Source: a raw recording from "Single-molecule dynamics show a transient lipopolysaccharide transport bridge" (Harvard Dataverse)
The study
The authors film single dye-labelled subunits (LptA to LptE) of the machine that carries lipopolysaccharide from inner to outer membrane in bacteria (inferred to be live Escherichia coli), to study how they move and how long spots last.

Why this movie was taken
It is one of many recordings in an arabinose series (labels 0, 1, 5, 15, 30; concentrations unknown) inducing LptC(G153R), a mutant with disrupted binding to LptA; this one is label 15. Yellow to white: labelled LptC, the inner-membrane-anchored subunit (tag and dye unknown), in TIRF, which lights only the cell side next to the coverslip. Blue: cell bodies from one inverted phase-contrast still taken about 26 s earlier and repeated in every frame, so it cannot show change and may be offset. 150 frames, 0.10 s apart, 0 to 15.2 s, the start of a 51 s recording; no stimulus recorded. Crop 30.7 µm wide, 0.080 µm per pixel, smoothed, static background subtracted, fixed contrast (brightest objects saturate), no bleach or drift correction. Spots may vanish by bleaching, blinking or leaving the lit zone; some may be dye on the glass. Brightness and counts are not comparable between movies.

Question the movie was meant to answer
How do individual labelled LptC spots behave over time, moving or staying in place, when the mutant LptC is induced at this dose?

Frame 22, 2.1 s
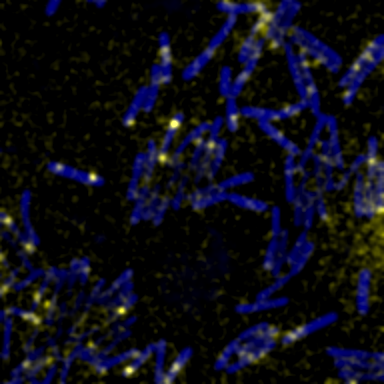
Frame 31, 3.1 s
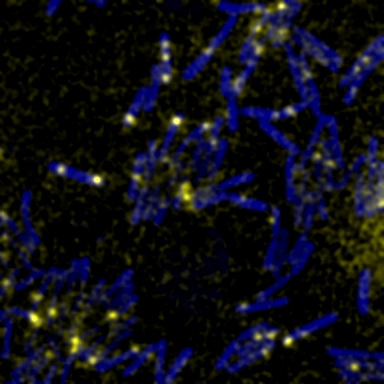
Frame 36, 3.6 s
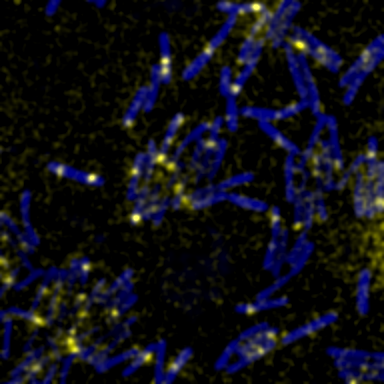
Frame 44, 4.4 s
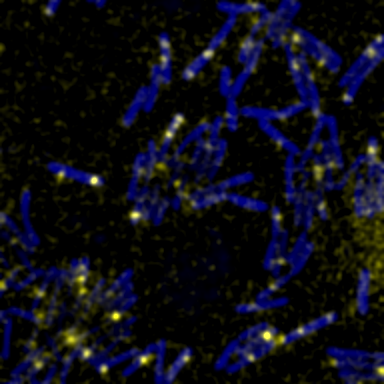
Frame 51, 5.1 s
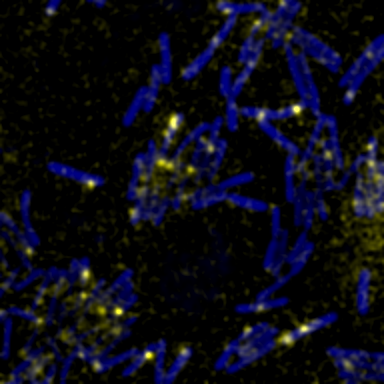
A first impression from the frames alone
One compact LptC spot may creep inward and then back outward along a single rod for about 3.5 s. Seen: a compact spot is present in every sampled frame from 2.1 to 5.6 s. It moves roughly 0.7 to 0.8 µm inward by 3.1 s, lingers, and is about 1.2 µm back toward the edge by 5.6 s, always along roughly one line. The notes treated this as two separate dwells (to 3.1 s, and 4.4 to 5.1 s). Known: single-helix inner-membrane proteins normally smear or leave within a few 0.1 s frames, and outer-membrane partners are nearly immobile. Inference: a state between the two, lasting seconds, would suit LptC on LptB2FG without a bridge. It would also suit LptC tethered to a partial bridge, or repeated brief binding. Reversing direction argues against stage drift and against steady transport. Crowding means one molecule could have replaced another.

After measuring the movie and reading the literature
One LptC spot wanders by ordinary membrane diffusion
A labelled LptC spot really drifts about 0.9 micrometres inward and then 1.1 micrometres back along one bacterium over four seconds, but its speed is mid-range among 113 long-lived spots and its path is an uncommon yet not exceptional example of what ordinary diffusion gives.

LptC is anchored in the inner membrane, joins LptB2FG and can be tied to the outer membrane through LptA. A fully bridged molecule should hardly move; a released complex should wander. The first reader thought one spot crept in and out along a rod, perhaps in a state between the two.

Tests that could not be run come first. No other Lpt subunit was available for comparison, the source paper would not open, and movement of this single rod cannot be checked. My counts of split frames failed their own control.

What is seen: in one cell, a compact spot appears abruptly at frame 19, moves 0.86 um inward (frames 23-31), lingers, moves 1.14 um outward (frames 42-57) and vanishes after frame 59. It stays on the axis of one rod. Its brightness is the same early and late, and about 25 neighbours per frame show no matching drift, though two of six nearby tracks happen to follow a similar course. It may not be one molecule: frame 33 shows two half-bright peaks, and frame 41 a dropout. Cut at these breaks, the two long segments still diffuse at 0.104 and 0.107 um2/s.

The speed is unremarkable: 0.099 um2/s, the 64th percentile of 113 long tracks from five movies. Thirty-six of 113, ten of them among 34 from uninduced cells, turn back by at least 0.7 um. Steps show no lasting direction beyond the correlation expected from exposure blur. The tracker recovers injected diffusion of 0.005 to 0.1 correctly.

Some measurements lean the other way. Opposite runs as fast as these occur in only 7 of 113 real tracks, and in about 2% of Brownian simulations at 0.1 um2/s, rising to about 5% at 0.13 and 9% at 0.15. My earlier 14% ignored direction and is withdrawn. So this path is uncommon, but among 34 long tracks in the movie one such path is not surprising, and it was chosen by eye. Long tracks from the two uninduced movies were also slower (median 0.057 against 0.082, p = 0.03), although the larger set of shorter tracks shows no clear difference (p = 0.28). I therefore do not claim that arabinose has no effect.

About 0.1 um2/s is normal for E. coli inner-membrane proteins: 0.13 for TatA and 0.05 to 0.40 for single-helix foci (PMC4276291). Spots moving at this rate can stay compact and visible for seconds, contrary to the reader's premise. That this spot was LptC in an unbridged complex is inference; its partners and the cause of its disappearance are untested. A partial-bridge state is not excluded, but nothing here calls for it. This is one more example of known behaviour.

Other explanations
Identity question, separate from the kind of motion: two or more molecules in succession, about 20-25%. For: the double peak in frame 33, the dropout at frame 41 and several other spots later in the same rod. Against: equal brightness and nearby position before and after. The two long segments each diffuse at 0.10-0.11, so the motion reading survives either way.
Motion rivals:
- A partly tethered or partial-bridge state: about 8%. For: slower than a lone helix by FRAP (0.4 um2/s); D 0.029 in the 7 lingering frames; and uninduced long tracks are somewhat slower, so mobility may depend on the mutant. Against: D is mid-population. Deciding tests (LptB, LptF or LptD filmed the same way) cannot be run here.
- Directed motion: about 5%. For: 0.7 um/s outward for 1.5 s, and fast opposite runs are uncommon in simulation. Against: it reverses, and no step persistence beyond lag 1.
- Motion of the sample: about 3%. Field-wide drift is excluded by neighbours; wobble of this one rod is untestable because the phase image is a still.
- Dye fixed to the glass: excluded by 1.2 um of motion.

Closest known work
Nearest opened: PMC4276291, E. coli inner-membrane proteins by TIRF and FRAP; D 0.13 (TatA-GFP), 0.05-0.40 (single-helix foci), 0.4 (single helix, FRAP). Same: mobility of about 0.1 um2/s. Differs: other proteins and multi-molecule foci. Left as new: nothing beyond one further example with LptC.
- PMC6120080 (opened): B. subtilis; mobile and nearly immobile populations, D falling with helix number, no directional bias; different organism and proteins.
- PMC5852019 (opened): E. coli TolA moves freely until a transenvelope bridge restricts it; same idea, different system.
- PMC5147803 (opened): TonB and FepA confined diffusion with exposure blur modelled; different proteins.
- PMC12498426 (opened at keyword passages): cites the source paper; LptC conformational dynamics in vitro, no tracking in the passages read.
- PMC10842706: source paper, not readable.

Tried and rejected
Field-wide drift (a phase-correlation check failed on a software option). Repeated frames. Saturation (0.03% of pixels). Directed motion (step correlations). A nearly immobile molecule: D 0.02 never gives the target's turn in 400 simulations or its opposite runs in 4000. The tracker does find slow tracks: 11 of 113 below 0.02 um2/s.
Withdrawn: the direction-blind 14% simulation. Void: both split-frame counts, which failed their positive control.
Could processing produce it? Smoothing, 2x enlargement and static background subtraction cannot move a spot 1.2 um. Projection compresses motion across the rod, so transverse D is an underestimate. 100 ms exposure blurs steps and gives the lag-1 correlation. Choosing one event from a crowded, spot-rich crop favours striking paths. Linking is capped at 0.48 um per frame: injected D 0.3 is read as 0.18 and broken up, so faster LptC is under-represented, and percentiles apply to trackable spots only.

